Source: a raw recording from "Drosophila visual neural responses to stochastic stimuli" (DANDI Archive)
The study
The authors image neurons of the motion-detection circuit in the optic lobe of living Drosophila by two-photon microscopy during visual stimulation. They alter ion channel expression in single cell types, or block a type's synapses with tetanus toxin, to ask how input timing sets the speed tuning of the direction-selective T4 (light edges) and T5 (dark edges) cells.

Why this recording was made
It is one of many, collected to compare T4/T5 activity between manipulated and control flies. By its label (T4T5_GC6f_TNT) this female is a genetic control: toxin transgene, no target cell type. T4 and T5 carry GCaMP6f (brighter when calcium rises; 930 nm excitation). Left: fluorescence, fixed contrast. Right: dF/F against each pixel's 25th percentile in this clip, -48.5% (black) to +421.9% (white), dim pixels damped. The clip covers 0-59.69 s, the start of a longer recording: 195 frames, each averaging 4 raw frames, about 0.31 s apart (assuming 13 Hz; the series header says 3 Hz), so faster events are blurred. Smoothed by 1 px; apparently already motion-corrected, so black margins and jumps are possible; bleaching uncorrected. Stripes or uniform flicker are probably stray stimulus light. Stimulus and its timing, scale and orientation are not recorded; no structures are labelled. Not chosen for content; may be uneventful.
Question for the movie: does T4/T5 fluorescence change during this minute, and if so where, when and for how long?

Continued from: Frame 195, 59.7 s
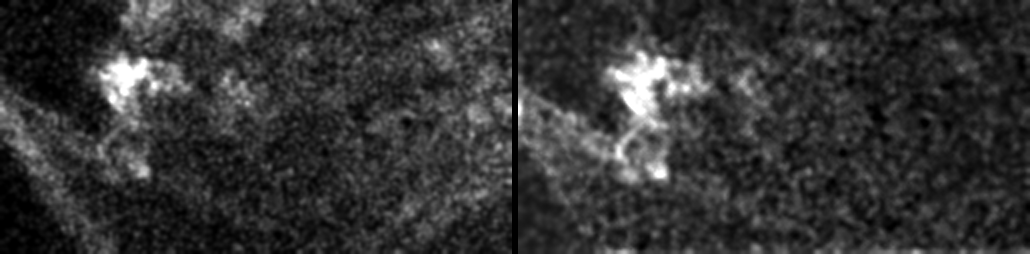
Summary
T4 and T5 neurons compare differently timed brightness signals and depolarize to motion in their preferred direction; calcium then enters, and GCaMP6f reports it. In this control fly, whose inputs should be intact, small groups of processes flared and faded in bouts. From 0 to about 4 s activity centred on the outer streak and the cluster below it. A second bout from 5.5 s reactivated the streak, spread across the field at 7.7 s and ended in a mid-field chain (peak 10.2 s), a ring (11.1 s) and groups beside the edge band by about 12 s. Broad responses began abruptly again at 32.0 s, lasting about 3 s, and at 56.3 s, ending in the most extensive flare of the clip at 59.7 s. Between them lay only weak local events, mainly at 23.4, 37.8, 41-43, 47.7-48.0 and 53.5 s. Visual drive is the best explanation of the bouts from 7.7 s on. Background in tissue-free corners, probably stray display light, cycles about every 24 s, and the broad onsets recur at about the same interval, near the start of each brightening. Four other flies of the dataset, one of them a control of each kind of check (two genetic controls and two manipulated flies), show the same light cycle, and the two controls also respond near 8, 32 and 56-58 s.

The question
T4/T5 fluorescence does change, clearly for strong events. The outer streak was active from 0.3 s to about 8.3 s with a pause near 4.9 s; mid-field and edge-side groups from about 9 to 12 s; a spot below the streak, then mid-field, then nearer the edge band from 32.0 to 34.8 s; and much of the field from 56.3 s, narrowing toward the edge band by 59.7 s. Most local flares lasted about 0.3-1.5 s, the streak core longer; broad bouts lasted about 3-5 s, and the last is cut off. Stray light raises apparent dF/F in dim tissue at about 14-21 and 37-45 s, but it does not account for the bouts, which begin while it is still low. Sideways drift is small; shifts in depth cannot be excluded for weak, diffuse changes. The saturated point at 48.3 s is probably not calcium. Direction tuning, and T4 versus T5, cannot be judged.

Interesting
1. The population follows the display's slow cycle. Broad activity starts near 7.7, 32.0 and 56.3 s as the light begins to rise, and silence returns while it holds steady. Confidence in visual drive is high, in what was shown low. The first bout, at 0-4 s, falls in a dark phase and has no counterpart a cycle later, so it remains unexplained. Stimulus logs would settle both.

2. Within the three later bouts, activity tends to move from the outer or middle tissue toward the edge band over about 2-4 s. A bright edge crossing retinotopic receptive fields would do this, though several sites overlap in time. Confidence is moderate in the order, low in the edge. Edges of known direction should reverse the order or abolish the responses.

3. Responses during darkening were weak here, limited to small groups at 23.4 and 47.7-48.0 s. T5 terminals may lie mostly out of this plane, or the stimulus may have suited these cells poorly. Confidence is low. T4- and T5-specific drivers and imaging at several depths would distinguish these.

